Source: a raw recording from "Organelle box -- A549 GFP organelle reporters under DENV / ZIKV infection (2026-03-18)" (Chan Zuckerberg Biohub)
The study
Live A549 human lung adenocarcinoma cells, each well carrying one GFP-tagged organelle marker, were imaged in 3D every 6 h on a spinning-disk confocal in two uninfected wells, one Dengue-virus well and one Zika-virus well. The collection allows organelles and cell shape to be compared across these conditions.

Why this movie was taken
It is one of 17 uninfected control fields with this marker (wells A4 and B4; this one is B4), not chosen for what it shows. Left: GFP-tagged ATG101, a marker for autophagosome formation sites, as a maximum projection that may not span the cells' whole depth; gamma 0.7, fixed contrast, the brightest parts can saturate. Right: label-free phase of the same field, one plane. 0.353 µm per pixel. There are only 4 frames, at 0, 6, 12 and 18 h after the first frame; filming began a few hours after virus was added to the infected wells. Cells can move, divide or detach unseen between frames. Bleaching, drift and focus are not corrected, and fields of one well may overlap.

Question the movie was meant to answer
Without virus, how do the ATG101 signal, its distribution in the cells, and cell number and shape compare across the four time points, as a baseline for the infected wells?

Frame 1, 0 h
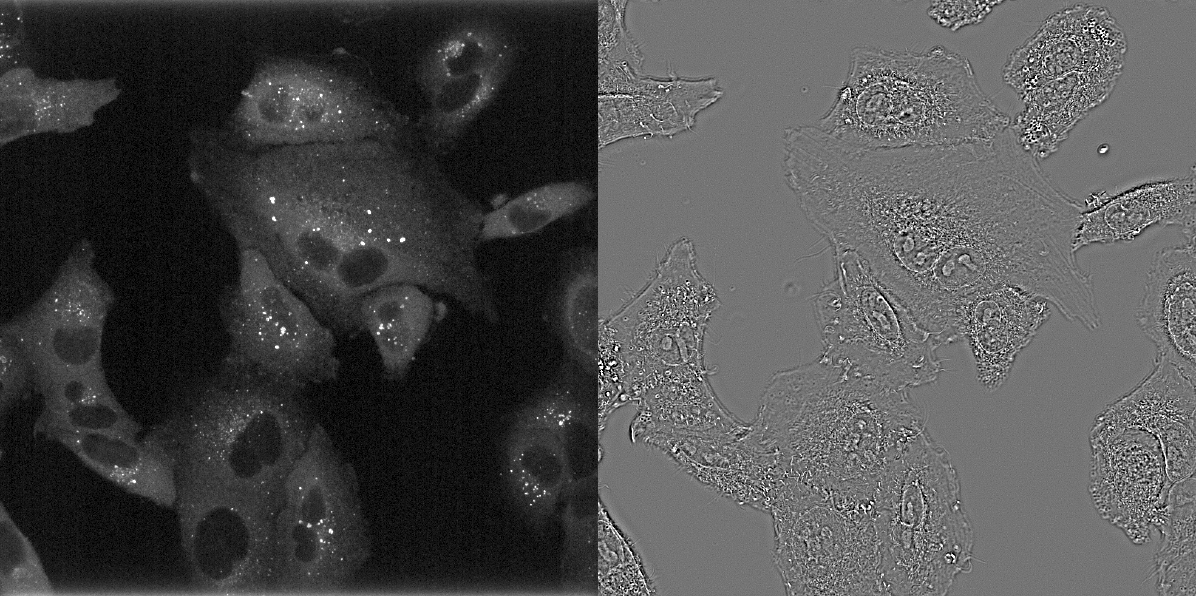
These are A549 cells, a lung adenocarcinoma line, carrying GFP-tagged ATG101. ATG101 is a HORMA-domain protein that stabilises ATG13 within the ULK1 kinase complex (ULK1, ATG13, FIP200). From other work, mTORC1 restrains this complex in well-fed cells; when restraint eases, it gathers on ER-associated sites and launches the phagophore, with ATG13 staying only about 3 minutes (PMC7138195). Frames 6 h apart therefore sample the standing population of assemblies, not individual initiation events. Dengue and Zika viruses rebuild ER membranes and engage autophagy, so this uninfected field shows what growth and time in culture do alone.

At the start, most ATG101 is dispersed through the cytosol and largely kept out of the nuclei, which appear as dark ovals, while nearly every cell also holds puncta, often clustered beside the nucleus. This fits basal autophagy, though puncta alone do not measure flux. Cells differ: the very large, flat central cell, apparently with two nuclei, packs many fine dots beside its nuclei and also carries about nine large, saturated spots. The largest spots may be clustered sites, tagged-protein aggregates or autofluorescent lysosomes. The cells are well spread and subconfluent, forming contacts in islands beside open substrate, with no obvious rounded mitotic or dying cells.

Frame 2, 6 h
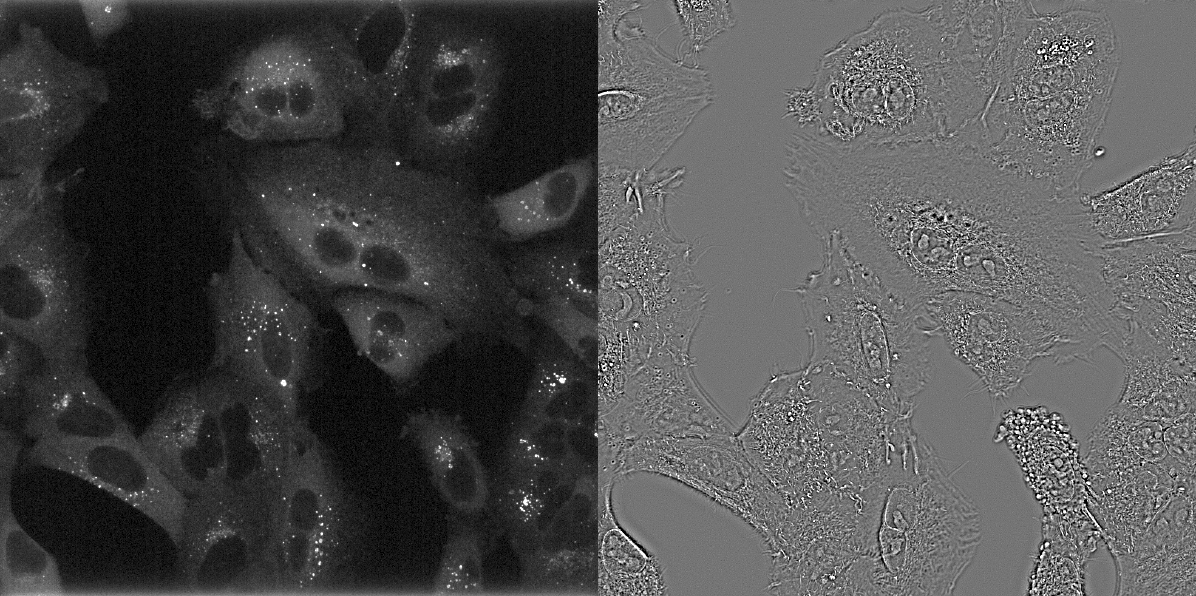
The cells keep moving and spreading, while ATG101 stays mostly cytosolic and punctate, as expected if basal autophagy continues without a field-wide induction. Cells on the left now extend broad, thin sheets over substrate that was bare, and a compact, granular cell occupies the gap at lower right. The field is more crowded, with about 27 cells against 21 at the start, counting those cut by the edge, but immigration and unseen division cannot be separated.

ATG101 assemblies change differently from cell to cell. The giant binucleate cell has gone from about nine large spots to about four and keeps small ones, while small round spaces that exclude ATG101, probably vacuoles or lipid droplets, stand out beside its nuclei, where they were only faint before. Its lower-left neighbour keeps its puncta about as widely scattered around the nucleus as before, with one large spot now at the nuclear edge. The giant cell's loss makes permanent aggregates less likely for some of its large spots, though movement out of the imaged depth could also remove them. The puncta-rich cells at the right edge show that there is no uniform decline.

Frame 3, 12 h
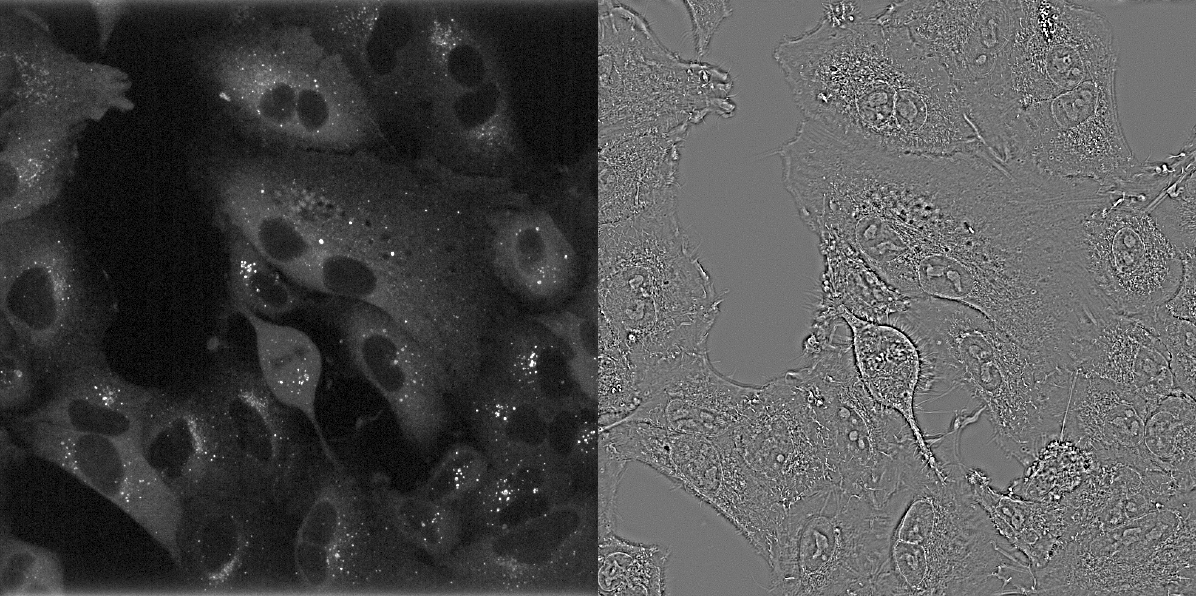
One cell below the giant binucleate cell is in mitosis, the first direct evidence in this field that division contributes to its growth. It has drawn in to a plump body with thin tails still attached. ATG101 now fills it with no dark nucleus, and only a narrow bar, where the signal falls to about half, excludes it. That bar is probably the metaphase plate: once the nuclear envelope breaks down, cytosolic complexes mix throughout while packed chromosomes keep them out. ATG101 puncta persist, mostly on one side of the bar. Other work disagrees on what this should mean: CDK1 is reported to take over the restraint of autophagy initiation (PMC7138195), but also to promote mitotic autophagy through ULK1 and ATG13 (PMC7282624). Since ATG13 normally stays at a site for only about 3 minutes (PMC7138195), these large spots are probably either longer-lived bodies or newly formed sites. Between this cell and the giant one, a small retracted cell holds its ATG101 in one tight juxtanuclear cluster; only one cell was evident in this area at 6 h.

The giant cell's group of round bodies is more prominent and now mixed: some exclude ATG101, as vacuoles or lipid droplets would, and others are brighter than the cytosol. Only about three large spots remain in it, so their number has not recovered. Elsewhere ATG101 stays cytosolic with perinuclear puncta, consistent with continuing basal autophagy, while neighbours spread and narrow the central gap.

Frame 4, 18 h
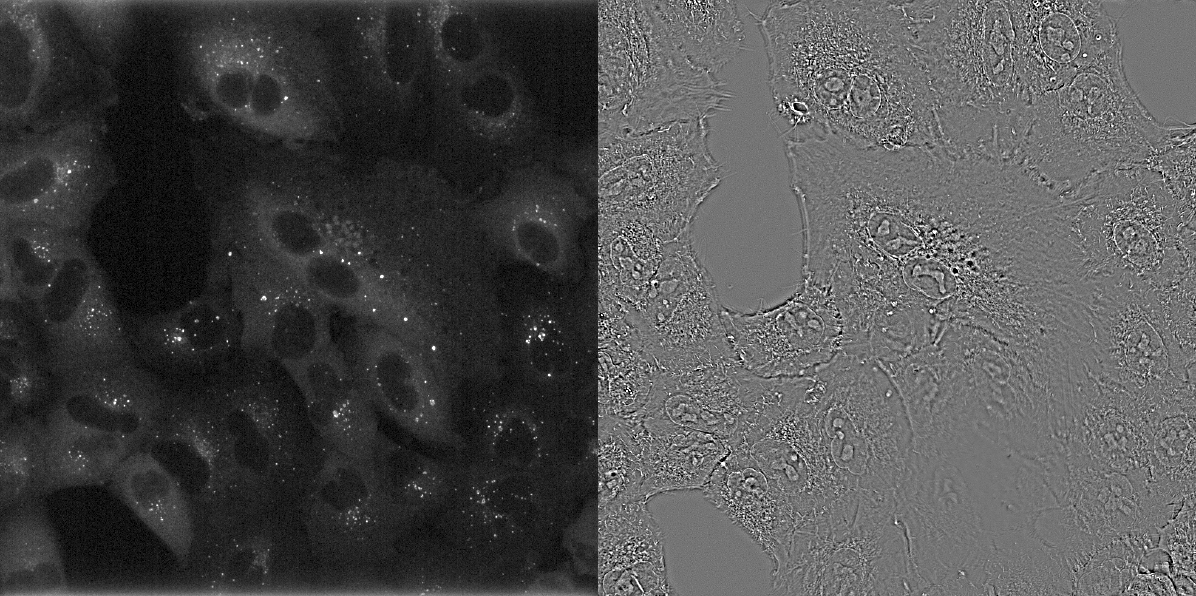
The mitotic cell has probably finished dividing. No condensed cell remains below the giant binucleate cell, and two spread cells with ATG101-excluding interphase nuclei lie close together there, although 6 h leaves their parentage unproven. Both hold perinuclear puncta, so assemblies were either shared between them or rebuilt after mitosis. The neighbour with the tight ATG101 cluster has apparently moved out and spread along the bare gap, keeping a cluster beside its nucleus. At the left, two nuclei with their own puncta lie where one large nucleus lay at 12 h, so a second division may have passed unseen, or a cell moved in.

The giant cell still carries both kinds of round body, with the brighter ones now clustered between and beside its nuclei and a few that exclude ATG101 among and beyond them. The bright ones may be enlarged lysosomes or autolysosomes with autofluorescent or tagged contents, but the marker cannot distinguish these.

Cells have closed most of the lower central gap and crowd the left side. Cytosolic ATG101 is dimmer around the nuclei of the cells that can be followed, by roughly 5 to 35% since 12 h. Thinning or focus could explain that, and phase is locally blurred at lower centre; shared bleaching is less likely, because other uninfected fields do not lose total signal over this interval. With puncta still cell-specific, the uninfected baseline is growth and spreading without obvious field-wide autophagy induction.

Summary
ATG101 stabilises ATG13 in the ULK1 complex, which starts autophagosomes at ER-associated sites. Most tagged ATG101 stayed in the cytosol and out of interphase nuclei throughout, with puncta often clustered beside the nucleus. This fits basal autophagy, although puncta do not measure flux.

At 0 h the A549 cells formed loose islands with open substrate between them. By 6 h they had spread and crowded together, and the giant binucleate cell had gone from about nine large spots to about four, a number that stayed low afterwards. At 12 h a cell below it was in mitosis: ATG101 filled the cell body except for a narrow bar, probably the metaphase plate, and puncta persisted. The giant cell's round bodies were more prominent, some excluding ATG101 and some brighter than the cytosol. By 18 h two interphase cells, probably the daughters, lay near the mitotic site, and spreading cells had closed most of the lower central gap. Division, spreading and probably immigration therefore filled the field while individual cells' ATG101 patterns shifted.

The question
The movie answers partly. ATG101 distribution is the clearest result: cytosolic with cell-specific, often perinuclear puncta in all four frames, and no obvious field-wide induction. Its intensity is less certain. Perinuclear cytosolic signal is lower at 18 h than at 12 h in the cells that can be followed, by roughly 5 to 35%. Thinning or focus could explain that; shared bleaching is less likely, because three other uninfected fields do not lose total signal over the same interval.

Cell number rises, by hand count including edge cells, from about 21 to 27 by 6 h, 28 at 12 h and 30 at 18 h, with an uncertainty of a few cells. Signal-bearing cells cover about 56, 71, 79 and 86% of the field. Only the 12 h mitosis directly shows division. Cells change from separated islands to a flatter, more continuous sheet, while still varying in size. One field without infected comparison cannot set the well's baseline.

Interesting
1. The giant cell's round bodies are mixed: at 12 and 18 h some exclude ATG101 while others beside them are brighter than the cytosol. The dark ones may be vacuoles or lipid droplets, the bright ones swollen lysosomes or autolysosomes with autofluorescent or tagged contents. That both kinds coexist is fairly clear, their identity uncertain. LAMP1 and lipid-dye staining, plus untagged cells, would test this.

2. The giant cell and its upper neighbour appear to keep two nuclei from 0 to 18 h, and at least two other cells show paired nuclei from 0 to 12 h. Paired nuclei also appear in another uninfected well, so this is probably common in the culture. Failed cytokinesis or cell fusion could produce it, and the giant cell may be senescent. I am fairly confident of binucleation, not its cause. Longer imaging with a histone marker, DNA content and p21 staining would help.

3. In the 12 h mitotic cell, puncta lie mostly on one side of the bar, so daughters might inherit them unequally. One projection makes this weak, and both probable daughters have puncta at 18 h. Published work disagrees on whether CDK1 represses (PMC7138195) or promotes (PMC7282624) autophagy in mitosis, so their activity is open. Imaging divisions every few minutes in 3D, with FIP200 or WIPI2, would separate inheritance from new assembly.

